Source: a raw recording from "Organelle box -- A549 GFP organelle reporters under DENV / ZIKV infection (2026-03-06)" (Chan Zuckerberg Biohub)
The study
Live A549 human lung adenocarcinoma cells, each well carrying one GFP-tagged organelle marker, were imaged in 3D every 6 h on a spinning-disk confocal, either uninfected (two replicate wells, A2 and B2) or infected with Dengue virus (well C2) or Zika virus (well D2).

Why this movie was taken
It is one of 16 uninfected fields with this marker, for comparison with 9 Dengue and 9 Zika fields; it was not chosen for what it shows. Left panel: GFP-tagged TOMM70, marking the mitochondrial outer membrane, as a maximum projection that may not span the cells' whole depth (gamma 0.7, fixed contrast, brightest parts can saturate). Right panel: label-free phase of the same field, one plane, reconstructed from brightfield. 0.353 µm per pixel. Only 4 frames, at 0, 6, 12 and 18 h after the first frame; no virus was added to this well. Cells can move, divide or detach unseen between frames. No correction for bleaching, drift or focus was added. The archive's virtual stains of nucleus and membrane are not shown. Fields of one well may overlap and are not independent replicates.

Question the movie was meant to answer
In uninfected cells, what do the mitochondria and the cells look like over 18 h, and what, if anything, changes?

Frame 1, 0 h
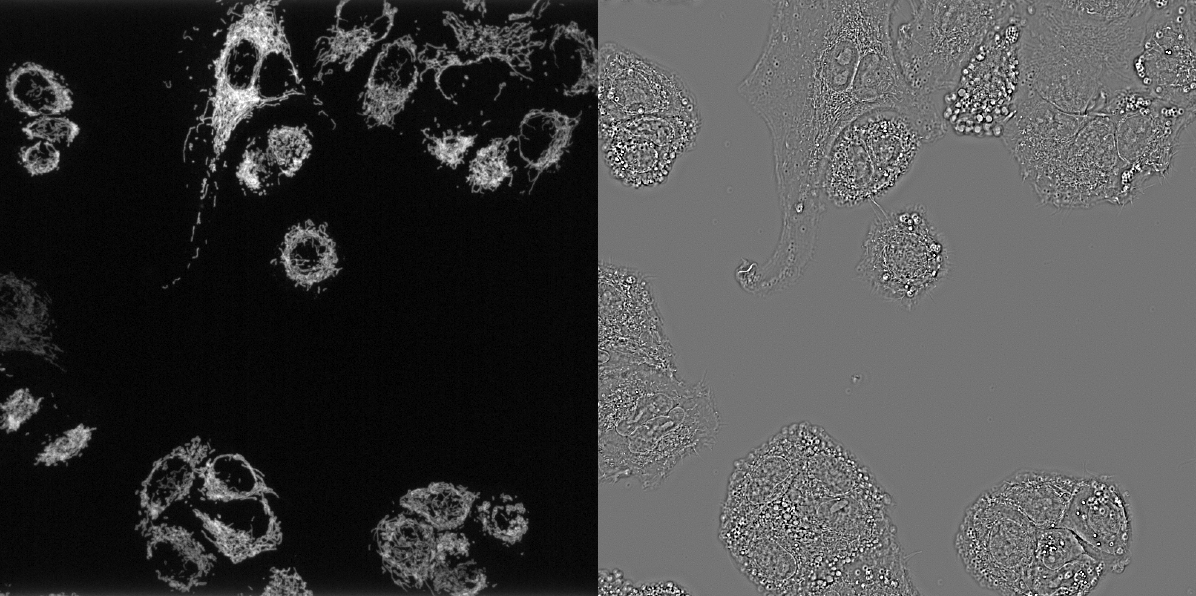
These are A549 cells, a lung adenocarcinoma line with alveolar type II features, growing as small epithelial islands with open substrate between them. GFP-tagged TOMM70, an outer-membrane receptor that helps bring cytosol-made proteins into mitochondria, outlines the organelles. Mitochondria normally fuse, divide and travel along microtubules, so their shape and placement reflect metabolism, stress and cell shape. Dengue and Zika have been reported to disturb this balance (PMC4696832, PMC7785723); this uninfected well shows how much varies without virus, though 6 h sampling misses individual fission and fusion events.

At the start, the population looks largely healthy but mixed. Most cells hold threadlike mitochondria in dense collars around unlabelled nuclei. One spread cell body, with two adjacent nuclei (one binucleate cell or two overlapping cells), sends out a long tail, where short mitochondria lie in single file, probably along microtubules. Rounder, compact cells crowd their mitochondria into tight rings or clumps; in the pair beside the tailed cell many already look short, though projection makes tubules hard to separate from fragments. A patch at the field edge is much dimmer, probably from lower tag expression or lying partly outside the imaged depth. Phase shows many refractile granules, possibly lipid droplets, lamellar bodies or vacuoles. One cell is covered in larger spheres that bulge past its margin, so these may be surface blebs instead, and the cell may be stressed.

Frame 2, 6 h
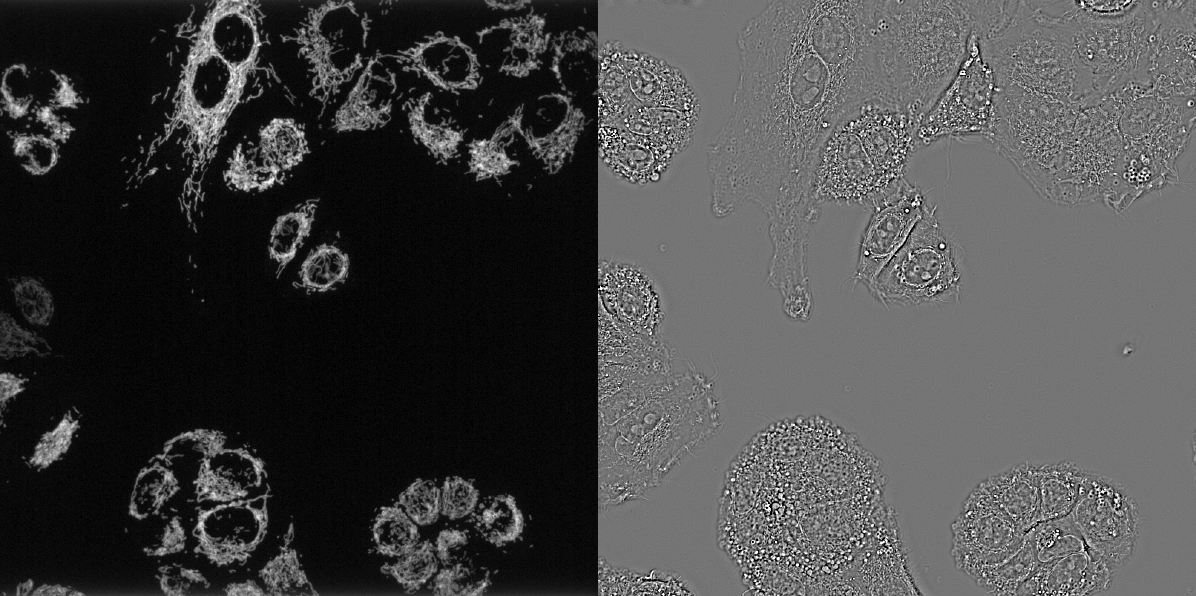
The population is proliferating: cell number has risen in several places at once. The solitary cell has probably divided, because two smaller flattened cells now lie side by side in its place, each with its own nucleus and collar of threadlike mitochondria. In the small rosette-like island, two large cells have been replaced by four smaller ones, so about five mitochondrial collars have become seven; two other islands also hold more nuclei. Mitosis itself fell between frames, so neighbours moving in cannot be fully excluded. In other cells, mitochondria fragment at mitosis and re-fuse afterwards (PMC10378656), which fits the tubular networks in these presumed daughters.

The large tailed cell has spread sideways and its two nuclei now lie end to end. Its tail persists in phase but has shifted, and mitochondria at its far end have thinned to a few dots. Net transport toward the cell body could do this, as could the tail moving onto new ground faster than mitochondria follow.

The sphere-covered cell now appears angular with far fewer large spheres. If it is the same cell, its tubular mitochondria weaken my suggestion of stress. No population-wide fragmentation or loss of TOMM70 signal is visible, so normal growth and motility alone substantially rearrange mitochondria.

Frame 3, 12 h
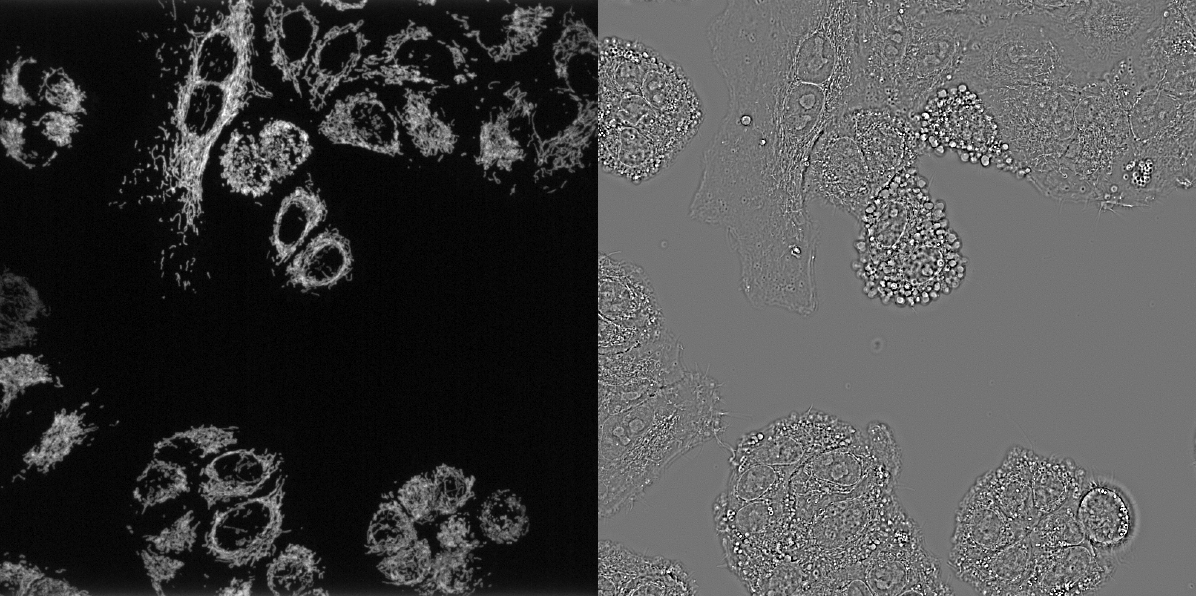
The two cells beside the tailed cell have flattened, and their mitochondria, already crowded and often short, now lie spread apart as short, thick pieces throughout both cell bodies. Fission outpacing fusion, or swelling, is probable, from local stress or in preparation for division: both nuclei are still outlined, so neither cell is in mitosis yet, but in other cells mitochondria already fragment in G2 (PMC3542011). With no virus added, fragmentation alone does not indicate infection. These cells show fewer coarse phase granules, whereas the presumed daughters of the solitary cell are now covered in refractile spheres yet keep tubular networks. The neighbour that bore spheres at the start has them again. Because many bulge past the cell edge, surface blebs are likelier than internal droplets, and they do not go along with mitochondrial fragmentation.

One rosette cell has rounded up with a bright phase rim, its mitochondria scattered as short elements. This fits mitotic entry, though detachment is possible. On the tailed cell's other flank, two flat nuclei lie where one was, from another division or a cell moving in.

The tailed cell has widened its tail into a broad sheet and short mitochondria have entered it in larger numbers than at 0 or 6 h, so the earlier thinning was reversible.

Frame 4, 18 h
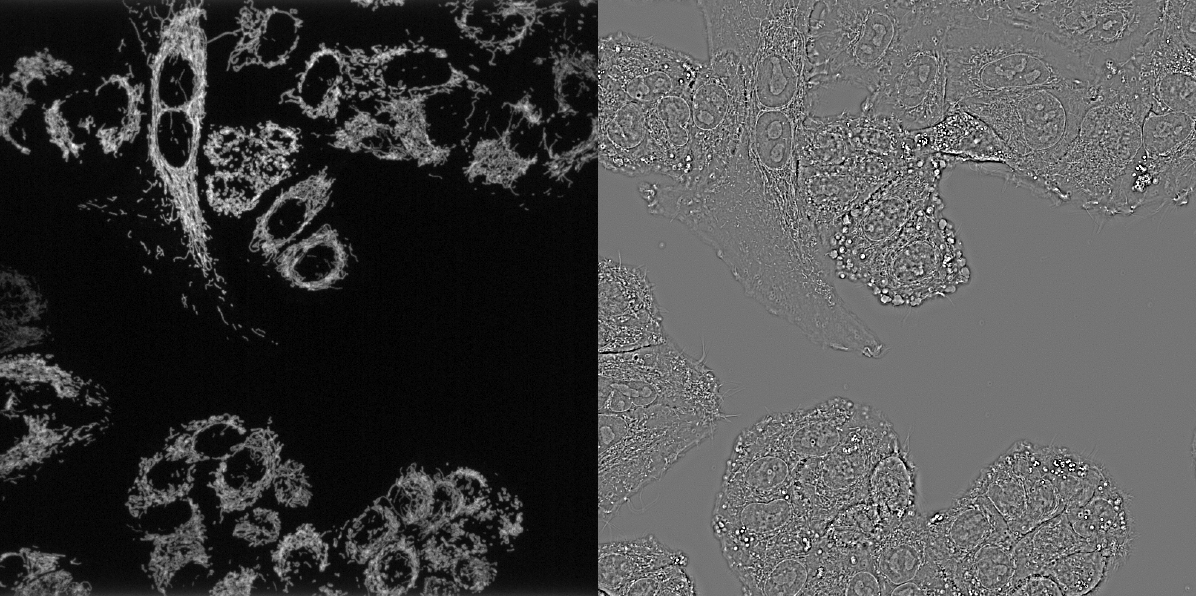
The pair with short, thick mitochondria has probably divided: its patch is larger and now holds more, mostly smaller, nuclear spaces, at least three and probably four, each ringed by mitochondria. That supports preparation for division as part of the explanation at 12 h. However, the mitochondria are still short here, whereas the earlier presumed daughters had long threads, so these cells either have only just divided or keep a lasting bias toward fission or swelling. Neighbours still holding long tubules argue against a well-wide cause.

The presumed daughters of the solitary cell have flattened, lost many surface spheres and lengthened their mitochondrial threads. The sphere-covered cell touching them is angular again, so this surface state looks reversible, as expected of blebs.

The rounded rosette cell is gone, and two flat cells carrying bright phase granules like its own fill its place, probably its daughters; this favours completed mitosis over detachment. In the neighbouring island, two compact cells with tight mitochondrial rings lie where one large cell was, probably another division. That island now meets the rosette, and another has spread against the tailed cell.

The tailed cell has swung its sheet into a pointed fan: bundled threads flank its nuclei, and short mitochondria follow toward the tip, probably on microtubules. Overall, uninfected cells multiply and remodel locally without general TOMM70 loss.

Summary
Mitochondria in these A549 cells form networks that fission, fusion and transport, probably along microtubules, keep reshaping as cells spread, move and divide. At 0 h, TOMM70 outlined threadlike collars around most nuclei, tight clumps in compact cells, and a single file of short mitochondria in one tailed cell. By 6 h, a solitary cell had been replaced by two smaller cells, probably its daughters, with tubular networks; two rosette cells had become four, other islands had gained nuclei, and mitochondria had thinned at the tail's far end. At 12 h, mitochondria had entered the widened tail, two cells beside it held short, thick mitochondria, and the presumed daughters and a neighbour were covered in refractile spheres, probably blebs. A rosette cell had rounded up with scattered mitochondria. By 18 h, two flat cells filled its place, the pair had become at least three and probably four cells, still with short mitochondria, and the spheres had receded. Cells covered about half the field at first and over two thirds at the end, so the population stayed viable and growing.

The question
The movie answers partly. Uninfected cells mostly keep tubular, perinuclear mitochondria in all four frames, with no general fragmentation; the typical TOMM70 signal of labelled pixels hardly changes while the labelled area grows from about 15 to 22% of the field. The overall change is proliferation and spreading, with probable divisions in several places from 0 to 6 h and again from 12 to 18 h. Local changes are reversible thinning of mitochondria in a tail (6 and 12 h), short, thick mitochondria in one pair and its probable daughters (12 and 18 h), and spheres that come and go (0 and 12 h). Short mitochondria or a bubbled surface therefore cannot by themselves indicate infection. One field cannot say how common these states are, 6 h gaps hide individual fission, fusion and division events, and no Dengue or Zika comparison is shown here.

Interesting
1. The adjacent pair showed short, thick mitochondria together at 12 h, then probably divided by 18 h. Mitochondria fragment in G2 before mitotic entry in other cells (PMC3542011), so the two may be sisters cycling in step. They already looked partly short at 0 h, and their probable daughters stay so, which leaves an inherited bias or a local stress possible. I am fairly confident of the altered shape, less so of the exact cell count or cause. Lineage tracking at minute intervals with a cell-cycle reporter, a membrane-potential dye and DRP1 inhibition would separate these.

2. Presumed daughters and a touching neighbour bore spheres together at 12 h, without mitochondrial fragmentation; the neighbour had spheres at 0 h and lost them twice. Contractile, nonlethal blebbing spread through contact or shared mechanics is possible; vacuoles remain an alternative. Confidence is moderate. A membrane label, an annexin V or caspase reporter, and myosin II or ROCK inhibition would test this.

3. The tailed cell's two nuclei stayed together for 18 h as it reshaped. A bright phase line runs between them, but mainly where the nuclei touch, and one mitochondrial bundle runs alongside both, making one binucleate cell likelier than two overlapping cells. It may have arisen by failed cytokinesis or cell fusion. Confidence is moderate. Membrane and DNA labelling would settle binucleation and ploidy; longer tracking would show whether it still divides.

